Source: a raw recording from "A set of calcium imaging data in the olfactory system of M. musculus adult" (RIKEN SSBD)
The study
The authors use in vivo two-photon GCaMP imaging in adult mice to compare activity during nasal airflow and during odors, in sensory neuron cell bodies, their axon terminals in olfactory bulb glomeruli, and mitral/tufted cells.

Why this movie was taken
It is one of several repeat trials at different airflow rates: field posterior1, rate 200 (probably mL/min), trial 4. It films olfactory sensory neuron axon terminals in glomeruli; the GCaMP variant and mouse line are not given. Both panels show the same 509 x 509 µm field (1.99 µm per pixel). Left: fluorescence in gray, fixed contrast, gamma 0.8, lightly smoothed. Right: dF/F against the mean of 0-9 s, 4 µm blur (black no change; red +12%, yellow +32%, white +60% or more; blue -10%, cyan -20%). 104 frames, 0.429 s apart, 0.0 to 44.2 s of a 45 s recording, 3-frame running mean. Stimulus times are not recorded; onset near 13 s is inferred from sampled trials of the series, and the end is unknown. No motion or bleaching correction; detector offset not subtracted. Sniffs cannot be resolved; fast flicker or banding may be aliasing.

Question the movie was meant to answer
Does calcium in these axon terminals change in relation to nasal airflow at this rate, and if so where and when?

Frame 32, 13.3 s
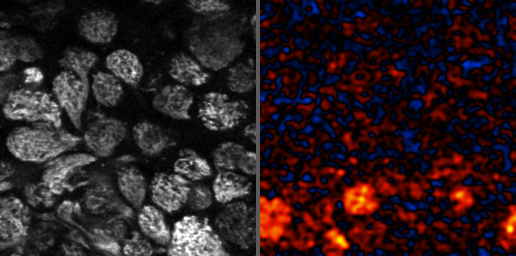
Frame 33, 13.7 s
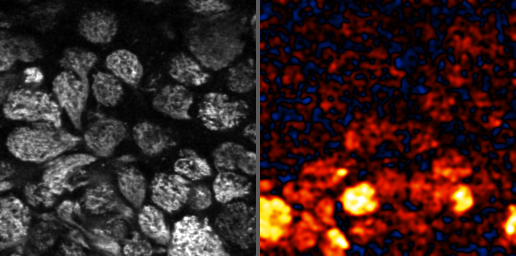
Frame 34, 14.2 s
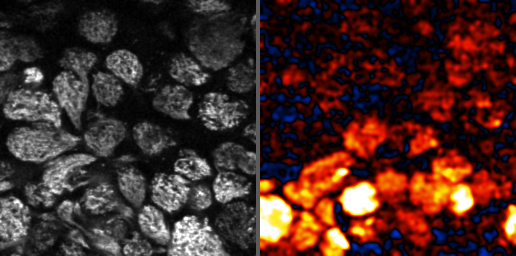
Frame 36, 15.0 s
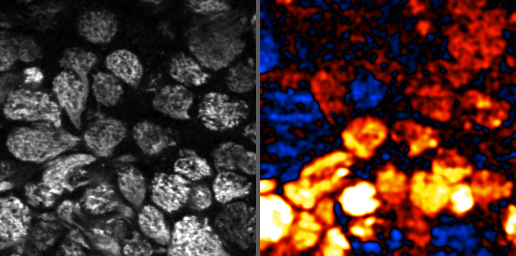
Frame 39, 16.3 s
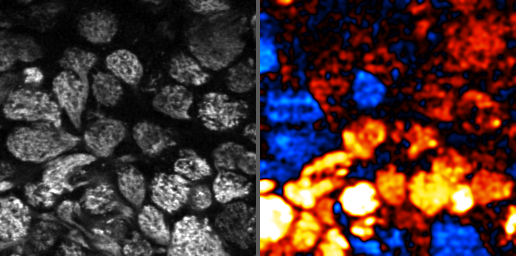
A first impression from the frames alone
One strip of the streaked glomerulus fires first and fades early, while the rest of that glomerulus rises later and holds. Seen in the close-up: the strip is faintly up at 13.3 s and clearly the hottest part at 13.7 to 14.2 s, when the rest is only weakly raised. It shrinks from about 16.3 s and is nearly gone by 20 to 21.5 s, while the two long strips and the lower lobe stay high. Established: axons in one glomerulus normally share one receptor and should behave similarly. Inference: the strip may be a separate fascicle, such as axons of passage to another fast responder, a different glomerulus overlapping in the optical section, or a true sub-glomerular group with fast adaptation. The notes mention the strip's early rise but not its separate decay.

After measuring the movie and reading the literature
Dim axon patch beside a glomerulus fades fast
In one mouse, when air flowed through the nose, a tiny dim patch of smell-nerve fibres in a dark pocket beside a brighter cluster lit up and halved within about two seconds, while most of the brighter cluster stayed active for several more seconds, in three of three recordings that showed the patch clearly.

Three limits come first. The strip is not part of the bright streaked glomerulus; its lead in time is slight and not unique; and its depth and receptor identity cannot be tested here. What stands is a fast fade, in three of three trials that show the same plane.

In this trial the strip rises to +257% at 14.6 s and halves within 1.7 s, keeping under a fifth of its peak by 20-23 s. The upper arm and lower lobe reach about 50% and stay raised for most of ten seconds. Trials 2 and 3 agree. Drawing the region on one trial and testing it on another gives the same fade in six of six pairs. Of about 800 random patches per trial on the streaked body away from the pocket and its rim, none fades as much. Elsewhere in the field some do, but none with half the strip's signal.

Three other movies, at a somewhat different plane, barely show the structure, so other airflow rates are untested.

The strip leads the upper arm in three of three trials, but leads the lower lobe clearly in only one. The dim responder and the large left glomerulus rise as early. All timing is from 0.43 s frames averaged over three, which blurs onsets and can hide sub-frame order. That averaging would blur, not create, a difference in decay of several seconds between neighbouring regions. The display exaggerates the strip, because percentages are taken over a low baseline without offset correction; its absolute change is large all the same. Lateral displacement is under 0.2 pixel and predicts at most a 3% change.

The strip lies in a dark pocket between the arms, with a darker line before the upper arm and similar puncta beside it. The likeliest reading is a separate fascicle or the edge of another glomerulus that adapts fast. It is not a simple feed to the dim responder, which stays active over nine seconds. Against this reading, the bright inner rim facing the pocket also fades early, although weakly, and no whole glomerulus with these kinetics was clearly found. A subdivided glomerulus therefore remains possible.

The nearest paper opened, PMC6265328, finds functional microdomains in a few percent of normal mouse glomeruli. Only the difference in fade under airflow is left as new, for one patch in one animal. The likely source, Iwata et al. 2017, could not be read. A z-stack through the pocket during airflow would decide.

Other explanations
1. True sub-glomerular group, same or different receptor, within one anatomical glomerulus: ~20%. For: the inner bright rim shares the strip's fast fade. Against: strip itself is dim, in a dark pocket, with a darker line to the upper arm; rim signal is weak and may be light or axons overlapping from the pocket.
2. Fibres feeding the dim fast responder: ~5%. For: equal early rise. Against: dim responder index 0.27, 0.28, 0.30 and half-decay 9.4-9.9 s, in 3 of 3 trials.
3. Motion, focus or display artefact: ~3%. Against: shift <=0.18 px, still present after the strip fades, predicted effect <=3%; local axial motion cannot be measured directly. Low baseline does exaggerate the colour.
4. Falling background from suppressed out-of-focus axons: ~2%. Against: fade persists after background subtraction; background change ~0.01-0.02 units against ~0.2.
5. Another cell type: ~2%, untested; the record says OSN terminals.
Not exclusive: the strip could be fibres of the same type as the small knob near (206,70), 3-trial index 0.61 to 0.95 depending on ROI size, r 0.78-0.83; no connection is seen in this plane.

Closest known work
Nearest opened: PMC6265328 (passages). Two-photon odour responses of mouse OSN terminals; functionally heterogeneous glomeruli in 4.8% (OMP+/- and OMP+/+ GCaMP3) and 24.7% (OMP-/-), with microdomains attributed to co-innervation by OSNs with different receptors. Same: a small bounded OSN patch behaving unlike the glomerulus it abuts. Differs: defined by odour tuning, not by time course under airflow. Left as new: only that this one patch differs in how fast its airflow response fades.

PMC8270923 (opened): Xenopus larvae, different presynaptic calcium patterns between regions inside a glomerulus, much smaller than trial-to-trial variation; odours, not airflow. It cites Wachowiak 2004 (not opened) for similar patterns with small variations within a glomerulus.

PMC13116878 (passages): states airflow responses in OSN axons of ~50% of glomeruli, amplitude differing between glomeruli; nothing at strip level in the passages read.

PMC3240484 (abstract opening only): ORN bursts with glomerulus-specific durations, rise times and latencies, which makes abutting axon groups with different time courses expected.

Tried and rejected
Motion and saturation as causes. Background subtraction: fade persists. First random-blob null gave 2%, 3% and 16% of body blobs at or above the strip; it was repeated with the rim separated, giving 0 outside rim and pocket and showing that the rim accounts for the overlap. Cross-trial ROI test, 6 of 6 passed. Search for a whole fast-fading parent glomerulus: of 26 responding segments (median index 0.32), five reach index above 0.8 but respond by only 8-23% dF/F, so none is a clear parent. Template-fit 'largest patches' are mostly suppressed glomeruli fitted with opposite-sign weights and were not used. 300_2 and 300_3 were not opened (five-movie limit).

